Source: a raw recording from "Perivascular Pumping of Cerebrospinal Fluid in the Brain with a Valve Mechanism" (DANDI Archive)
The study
The authors image penetrating branches of the middle cerebral artery in living mice at two depths, 0 and 100 µm, and puff air at the whiskers to study the blood-flow response to neural activity. They ask how arterial wall motion might relate to cerebrospinal fluid movement in the spaces around these vessels.

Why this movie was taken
It is one of many recordings in the collection, not chosen for what it shows, and may be uneventful. It shows a male C57BL/6JRj mouse, 104 days old, at the upper plane (0 µm). FITC dye in the blood makes vessel lumens bright, so their width reports diameter; the vessel wall and cerebrospinal fluid are not labelled. The single grayscale panel has the penetrating artery in cross-section, the round profile near the centre, with other vessels around it whose type is not stated. By protocol timing, baseline is 0 to 30 s, air puffs 30 to 60 s, and no stimulus 60 to about 91 s. Each of 180 frames averages 30 raw frames (0.5 s), so heartbeat pulsation is not resolved. Contrast is fixed; motion and bleaching are uncorrected. Scale is not recorded; the picture may be rotated or mirrored.

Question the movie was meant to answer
Does the artery's lumen diameter change before, during or after whisker stimulation, and if so when and how?

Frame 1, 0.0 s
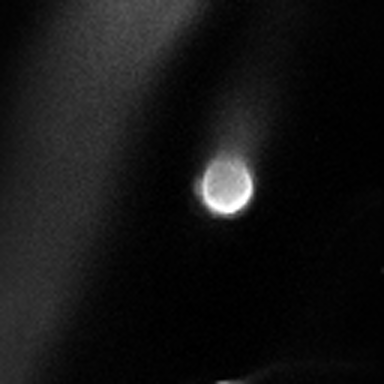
The penetrating artery carries blood from the pial surface down into the cortex, and its diameter sets much of the resistance to flow into the tissue below. A ring of smooth muscle, unlabelled here, holds it partly constricted. In other work, whisker-evoked activity in barrel cortex relaxes this muscle through signals from neurons, astrocytes and endothelium, and the artery widens within a few seconds. Resting arteries also drift in tone over roughly ten seconds. Any such wall motion would displace the fluid around the vessel, which is why the authors measure it.

At the start of baseline, with no puffs yet, the artery is open and perfused: dye fills a nearly round lumen with a sharp edge. The core is dimmer than the rim, probably because red cells exclude the dye and crowd the centre, leaving a plasma-rich layer along the wall. The rim is thickest on the side away from the faint tail, which is probably the out-of-focus parent segment bending down into this plane. A small bump on one flank may be a side branch. The broad, dim vessel alongside lies out of focus, and its type is unknown. One frame gives a reference diameter but cannot show whether tone is steady.

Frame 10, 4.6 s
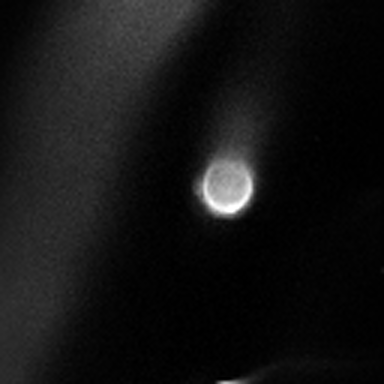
The artery holds its tone through these first seconds of baseline. The lumen's two flanks and its far wall stay where they began to within about 1%, so the smooth muscle ring shows no net contraction or relaxation large enough to see. This is the expected state without puffs, when the muscle probably balances blood pressure with steady partial contraction, though under five seconds is too short to rule out a slow drift in tone.

Dye on the side where the artery meets its presumed parent segment flickers by a few percent from moment to moment, with no lasting trend and no matching change in width. A slight shift in the depth of the imaged slice, perhaps from breathing or brain movement, or changing red cell content could explain this better than wall motion. Diameter is therefore best judged across the flanks, where the edge is sharp.

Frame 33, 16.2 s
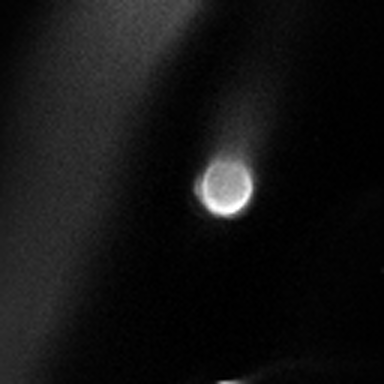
The artery keeps nearly the same tone through mid-baseline, so its smooth muscle shows no clear constriction or dilation before the puffs. The lumen is about as wide across its flanks as at 4.6 s. This window is long enough to have caught a large spontaneous swing in tone on the ten-second scale, and none appears, though a change of a few percent could be missed.

What does change, gradually, is the artery's outline: the far wall sits slightly farther out, its plasma-rich rim looks broader and softer, and the bump on the flank is more distinct. A small relaxation could push the far wall outward, but it should also widen the flanks. Slow movement of the brain, bringing a slightly different depth of a tilted, curving artery into the plane, fits better, and would also bring the presumed side branch closer to focus. Far-wall position alone is therefore weak evidence for dilation.

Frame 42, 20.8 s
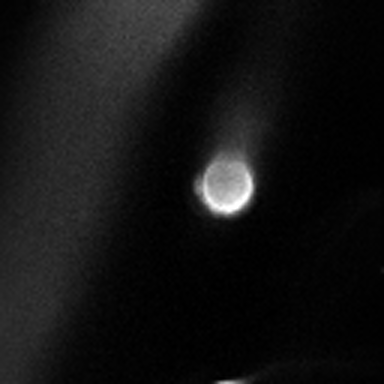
The artery still shows no change in tone: its lumen is as wide across the flanks as at 16.2 s, so the smooth muscle ring is probably holding a near-constant contraction as baseline passes twenty seconds. A change of a few percent could still be hidden.

The small changes are along the artery's long direction. The far wall, which had drifted outward by 16.2 s, now sits slightly back toward the presumed parent segment, and the lumen looks a little rounder. On the opposite side, dye next to the lumen border is somewhat brighter, so the artery merges into its tail over a broader shoulder. A constricting ring should draw in the flanks too, and they have not moved. This partial reversal supports the earlier reading that brain movement shifts which level of a curving artery is sampled. It also means that the coming puffs should be judged by flank width, not by the far wall.

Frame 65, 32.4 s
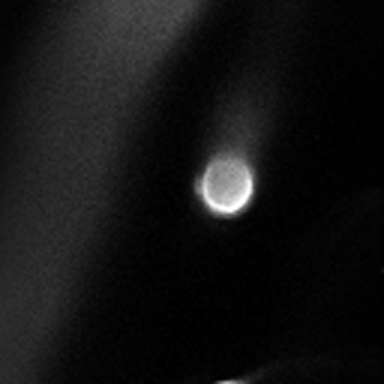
The artery shows no dilation yet, although by protocol the puffs have been running for about 2.4 s. Its lumen is as wide across the flanks as at 20.8 s to within about 1%, so the smooth muscle ring has not visibly relaxed. That is still within the ordinary delay: in awake mice, penetrating arterioles most often begin to dilate 1 to 3 s after whisker stimulation starts [PMC7758506]. A response could be just about to begin, small, or absent.

Around the expected puff onset, at about 30 to 32 s, the lumen is 1 to 2% narrower than its baseline average and then recovers by 32.4 s. This is barely larger than the variation seen before the puffs, so it could be a small swing in tone or brain movement rather than an early constriction. The length of the lumen toward the presumed parent segment and the far wall stay within about 1% of where they were at 20.8 s.

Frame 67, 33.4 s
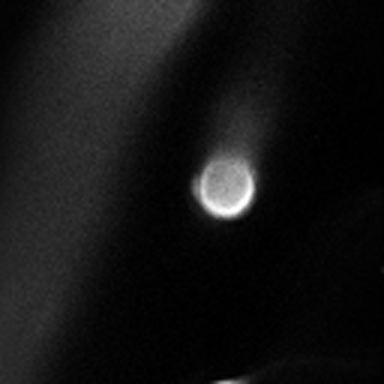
The artery now begins to dilate, about 2.5 to 3.5 s after the expected puff onset. Both flanks move outward, first slightly at 32.9 s and then clearly within the next half second, and the lumen ends up roughly 6 to 8% wider than at 32.4 s. The far wall moves out with them, and the presumed side branch is carried outward on its flank. Neighbouring vessels barely shift, so sideways movement of the brain cannot explain the widening. A change in imaged depth could still add to it, but opposite walls separating this quickly fit relaxation of the smooth muscle ring better.

The delay fits neurovascular coupling, near the late end of the usual 1 to 3 s: signals from active barrel cortex probably lower calcium in the muscle, letting blood pressure push the wall out. A spontaneous swing in tone could coincide, although baseline width varied by no more than about 1 to 2%. The expanding wall should displace the surrounding fluid, which is unlabelled here; in simulations, dilation on this time scale exchanges fluid between the space around the artery and the subarachnoid space [PMC7441569].

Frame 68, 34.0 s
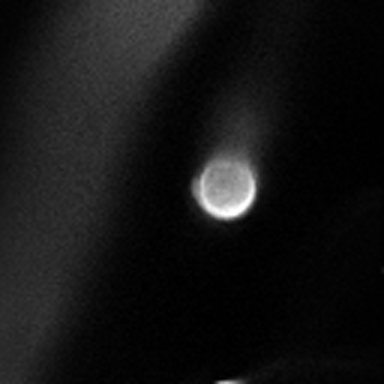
The artery is still widening quickly: in this half second it gains roughly another 5 to 7% across its flanks, about as fast as in the step just before, and stands 11 to 15% wider than at baseline. The smooth muscle ring is probably still losing tension, with blood pressure pushing the wall out as it does. Nothing yet suggests that the dilation is near its peak.

The flank opposite the presumed side branch and the far wall move out most, and the flank carrying the branch moves out less. A small sideways movement of the brain added to a symmetric expansion could produce this, so it need not mean that one side of the muscle relaxes more. The outer edge of the branch, which had been carried outward, now moves very little.

On the side facing the presumed parent segment the border does not move outward. That side probably still reflects imaging depth, so flank width remains the better evidence for dilation.

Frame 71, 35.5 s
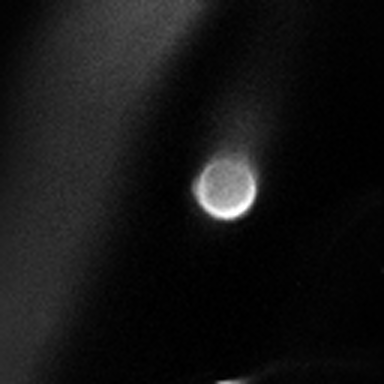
The artery reaches its widest point about 4.5 to 5 s after the expected puff onset, at 34.5 to 35.0 s, when the lumen is roughly 12 to 18% wider than at baseline. The smooth muscle ring has probably lost most of the tension it will lose, and stretched elastic wall may now take up more of the load. By 35.5 s the bright rims are still near their widest separation, but the outer edge has already come in by 1 to 2%, so the expansion has stopped and a retreat may be starting.

The last gain up to the peak is shared by both flanks and the far wall, as expected when a whole ring relaxes. The outer edge of the presumed side branch hardly moves meanwhile, so the widening lumen closes the gap to it and it protrudes less. Dye in the lumen core and in the tail dims slightly. A small change in imaged depth or a higher content of red cells, which exclude the dye, could cause this, and a depth change would add to the apparent width.

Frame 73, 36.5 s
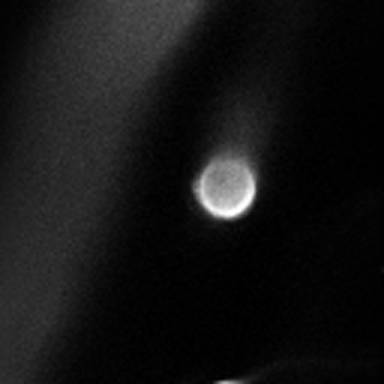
The artery has begun to narrow about 6 s after the expected puff onset. Its flanks come about 3% closer together within this second, and both flanks and the far wall move inward, so the peak has passed although by protocol the puffs continue. The lumen is still about 8 to 14% wider than at baseline. The smooth muscle ring is probably regaining tension: the early dilator signals may be fading, or the stretched muscle may be answering the higher wall stress with a myogenic contraction. Neither is visible here.

On the flank carrying the presumed side branch the rim sharpens and the branch stands out again as the lumen edge draws away from it. The border facing the presumed parent segment varies as it has before, so a shift in imaged level may contribute. However, the far wall and both flanks all move inward, which fits a contracting ring better than a change of level alone.

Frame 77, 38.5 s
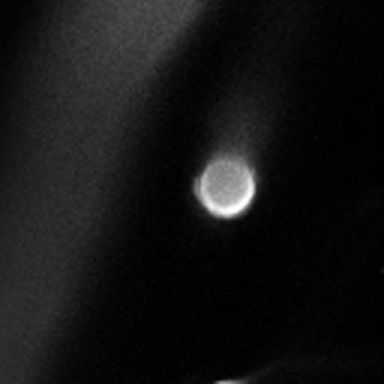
The artery keeps narrowing about 8.5 s after the expected puff onset. Its flanks come another 3 to 4% closer together over these two seconds and the far wall draws in with them, leaving the lumen roughly 5 to 9% wider than at baseline. The dilation is therefore a peak followed at once by a steady retreat, with no plateau. The smooth muscle ring is probably regaining tension more slowly than it lost it, since the retreat has already lasted longer than the rise. As the wall comes inward, surrounding fluid should be able to return.

The border toward the presumed parent segment becomes more distinct. The presumed side branch now looks like a thin strip separated from the lumen by a dark line, so it may be a small neighbouring vessel instead. The line appears as the artery's edge withdraws, as expected if the retreating wall opens a gap, although a slightly different imaging depth could also help reveal it.

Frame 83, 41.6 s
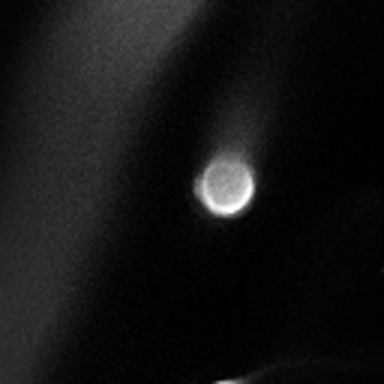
The artery continues to lose its dilation about 8.5 to 11.6 s after the expected puff onset, while puffs should still be running. Both flanks and the far wall draw inward, mostly by about 40 s, and the lumen ends only about 3% wider than at baseline. Most of the peak widening is therefore gone within about 7 s of the peak.

The smooth muscle ring is probably regaining tension. Barrel cortex may be adapting to repeated puffs, early dilator signals may be fading, or a myogenic response may be opposing the stretch; a spontaneous swing in tone is also possible. Inward movement of the outer wall should let some surrounding fluid return.

The tail brightens, so changing depth probably contributes a little. The flank with the small bump retracts more than the other, exposing more of the bump, whose outer edge moves in only slightly. The dark separating line fades, so whether it is a branch or a neighbour remains unresolved.

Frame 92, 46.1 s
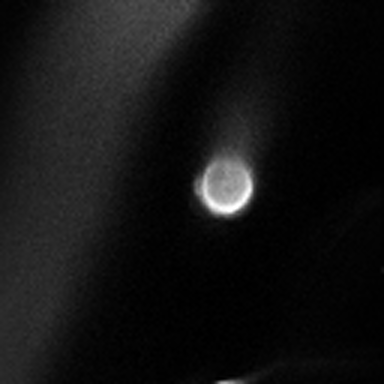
The artery gives back the last of its dilation and is at its baseline width by about 45 s, some 15 s after the expected puff onset. Its flanks lose the remaining 2 to 3% of widening gradually, mostly on the flank opposite the small bump, and at 46.1 s the lumen is within about 1 to 2% of its width before the puffs. The smooth muscle ring has therefore probably regained its resting tone although, by protocol, puffs still reach the whiskers. Either barrel cortex no longer drives dilation strongly, or constricting influences now balance it.

The response so far is a brief transient: a rise of about 2 s followed by a decline of about 10 s. The far wall returns to its baseline position too, and the lumen does not lengthen toward the presumed parent segment, so the whole outline is close to where it started. The bump holds its position, so its identity stays unresolved.

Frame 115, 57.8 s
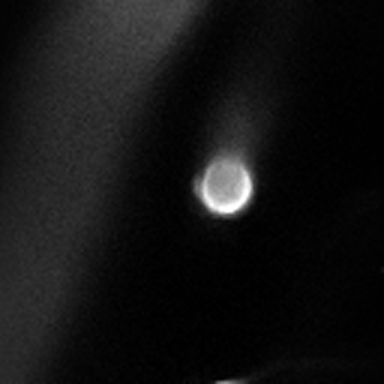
The artery holds close to its baseline tone through most of the remaining puff period, about 16 to 28 s after expected onset. Its flanks stay within 1 to 2% of their width before the puffs until about 53 s, and by the end they may be 1 to 3% closer together, near the measurement limit. The smooth muscle ring therefore shows no second dilation while puffs should continue. In awake mice given 30 s of whisker stimulation, penetrating arterioles dilate early and then widen further as stimulation goes on, a late phase that depends partly on astrocyte calcium [PMC9780254]. No such late phase appears here, perhaps because of adaptation or brain state, neither of which this recording reports.

The far wall ends about where it began. The bump keeps its position beside the artery, and its identity remains unresolved.

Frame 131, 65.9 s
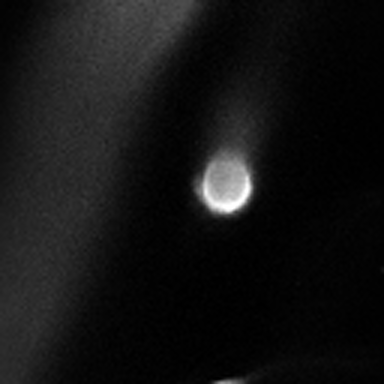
The artery narrows slightly below its baseline width around and after the time the puffs should have stopped. About 6 s after their expected end, its flanks are roughly 2% closer together than at 57.8 s, which puts the lumen about 2 to 5% below its width before the puffs. The change is slow and has no clear step at 60 s. The smooth muscle ring may be contracting a little more than at rest, as a post-stimulus undershoot or a slow drift in tone would both produce.

The far wall draws in toward the presumed parent segment, and the border there softens and merges with a slightly brighter tail, while the bump dims. The far wall and one flank moving inward fit a smaller lumen, but the brighter tail and dimmer bump suggest that the imaged level is changing as well. The bending artery could therefore look narrower partly because a different level is in the plane, and the size of the constriction is uncertain.

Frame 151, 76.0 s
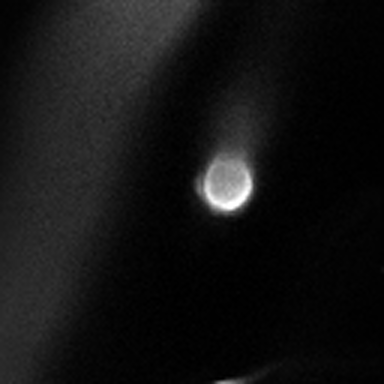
The artery goes on narrowing slowly from about 6 to 16 s after the puffs should have stopped. Its flanks come about another 2% closer together, leaving the lumen roughly 4 to 7% narrower than before the puffs, beyond the 1 to 2% variation of baseline. No new dilation appears. If the width is taken at face value, the smooth muscle ring now holds more tension than at rest.

The flank carrying the bump does most of the moving, the opposite flank stays nearly still, and the far wall draws further in. The bump's outer edge follows its flank inward. A ring contracting evenly while the brain shifts slightly sideways could do this, but a different level of the bending artery could too, so the constriction is probable rather than certain. The border toward the presumed parent segment regains a faint rim. The dark line between lumen and bump also becomes clearer as the lumen edge withdraws, again suggesting a small neighbouring vessel, though a branch joining outside this plane could look the same.

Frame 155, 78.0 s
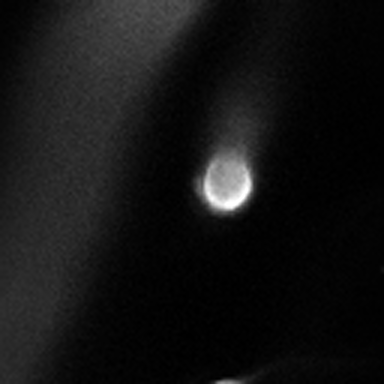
The artery keeps its tone through these two seconds, about 16 to 18 s after the puffs should have stopped. Its flanks stay the same distance apart to within 1 to 2%, so the smooth muscle ring shows neither a new dilation nor a clear further contraction. The lumen remains several percent narrower than before the puffs, so the slow narrowing has levelled off below the baseline width rather than at it.

The lumen does open again toward the presumed parent segment: the faint rim present at 76.0 s fades over the interval, and the border merges with a slightly brighter tail while the far wall holds still. The small bump dims slightly. A changed border and a brighter tail without any widening of the artery fit a shifted imaging level through the bending artery better than muscle relaxation.

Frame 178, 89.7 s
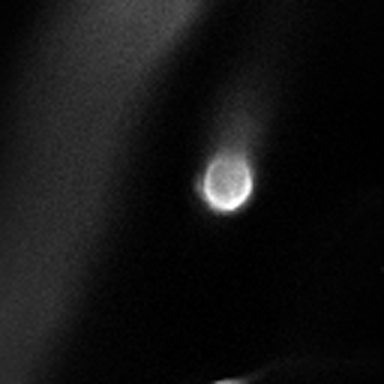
The artery holds its tone from about 18 to 30 s after the puffs should have stopped. Its flanks stay the same distance apart to within 1 to 2% and the far wall stays in place, so the smooth muscle ring shows neither recovery toward the baseline width nor a new spontaneous dilation. The lumen stays roughly 3 to 8% narrower than before the puffs. A steady wall should also displace little net fluid.

The shoulder toward the presumed parent segment is slightly rounder, with a faint rim on the flank carrying the bump, and the bump is a little dimmer. With flank width unchanged, a slightly different imaging level fits best.

Over the movie so far, the artery widened only after the expected puff onset, peaked within about 5 s, and lost all of the gain by about 45 s while puffs should still have been running. That timing supports a whisker-evoked dilation, but one trial cannot exclude a coincidental swing in tone. The later narrowing could be a true undershoot in diameter, but it developed alongside a brighter tail and a dimmer bump, so a change in imaging level may account for part of it.

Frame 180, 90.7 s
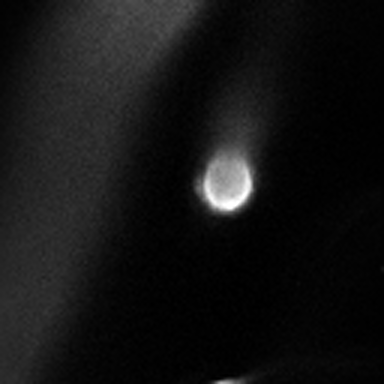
The artery keeps its tone through this last second, about 30 s after the puffs should have stopped. Its flanks stay the same distance apart to within about 1% and the far wall does not move, so the smooth muscle ring shows no net contraction or relaxation.

Only the side toward the presumed parent segment varies. The lumen's shoulder there changes shape slightly, and its border briefly gains a faint rim before blurring into the tail again, all within a second. The small bump also becomes slightly more distinct. A muscle ring tightening or relaxing should move the flanks as well, so a small shift in imaging level through the bending artery remains the better explanation.

The recording therefore ends with a steady lumen, a few percent narrower than before the puffs and with no sign yet of returning to that width.

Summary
The penetrating artery carries blood into the cortex, and the tone of its unlabelled smooth muscle sets lumen diameter. Flank width stayed within 1 to 2% through baseline and was still unchanged at 32.4 s. The lumen then widened fast: both flanks and the far wall moved outward from about 32.9 s, reaching a peak at 34.5 to 35.0 s, roughly 12% above baseline by the outer edge and 17 to 18% by the distance between the bright rims. There was no plateau. The artery began to narrow at about 35.5 s, was 5 to 9% wider than baseline at 38.5 s, about 3% at 41.6 s, and back at baseline by about 45 s, while puffs should still have been running. It stayed there until the mid-50s.

From about 57 to 76 s the lumen slowly narrowed further, to roughly 3 to 8% below baseline, and stayed there to the end. Loss and then recovery of muscle tension probably explain the transient. The late narrowing may be extra contraction, but the tail brightened and the bump dimmed over the same time, so a changed imaging level may account for part of it.

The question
Yes, the diameter changes. Before the puffs, no clear change appears (0 to 30 s). During them, the artery dilates about 2.5 to 3 s after expected onset, peaks 4.5 to 5 s after it at roughly 12 to 18%, and gives all of this back by about 15 s after onset. No second dilation follows during the rest of the puffs. After them there is no new dilation, and the width settles a few percent below baseline. The dilation itself is clear because opposite walls separate while neighbouring vessels barely shift. Two other recordings of the same mouse, one at this plane and one 100 µm deeper, show a similar rise from about 32 to 33 s, peak near 35 s and return by roughly 46 to 50 s, which makes a chance swing in tone unlikely. Puff timing still comes from the protocol, and depth was uncorrected.

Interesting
1. The artery dilated briefly although puffs should have lasted 30 s. In awake mice, penetrating arterioles widened further during 30 s of whisker stimulation, and returned to baseline soon after the first peak when NMDA receptors were blocked [PMC9780254]. Cortical adaptation, brain state or a missing astrocyte-dependent late phase could explain the short response here. I am confident of the early return, not of its cause. Neuronal and astrocyte calcium imaging during the same puffs could test it.

2. The lumen ended a few percent below its starting width. A model of mouse arterioles predicts such an undershoot when myogenic tone built up during dilation is slow to fade [PMC13138759], but here the dilation had ended well before the narrowing began. I am confident of the narrower outline and less so of true constriction. Depth-corrected diameter over repeated trials would decide it.

3. The lumen expanded toward the small bump, whose outer edge moved out about two-thirds as far as the lumen's flank and came back with it; at 38.5 s a dark line separates them. The bump may be a small vessel beside the artery that is pushed by its wall, or a branch joining outside the plane, although blur from the brighter, wider lumen could exaggerate its movement. My confidence is low. A depth stack, plus wall and fluid labels, would show what lies between them.

4. The dye-rich rim stayed thickest at the far wall throughout. Flow around the presumed bend may keep red cells off that wall, though tilt or light absorption could mimic this. I am sure of the asymmetry, not the cause. Labelled red cells and imaging at several depths would test it.

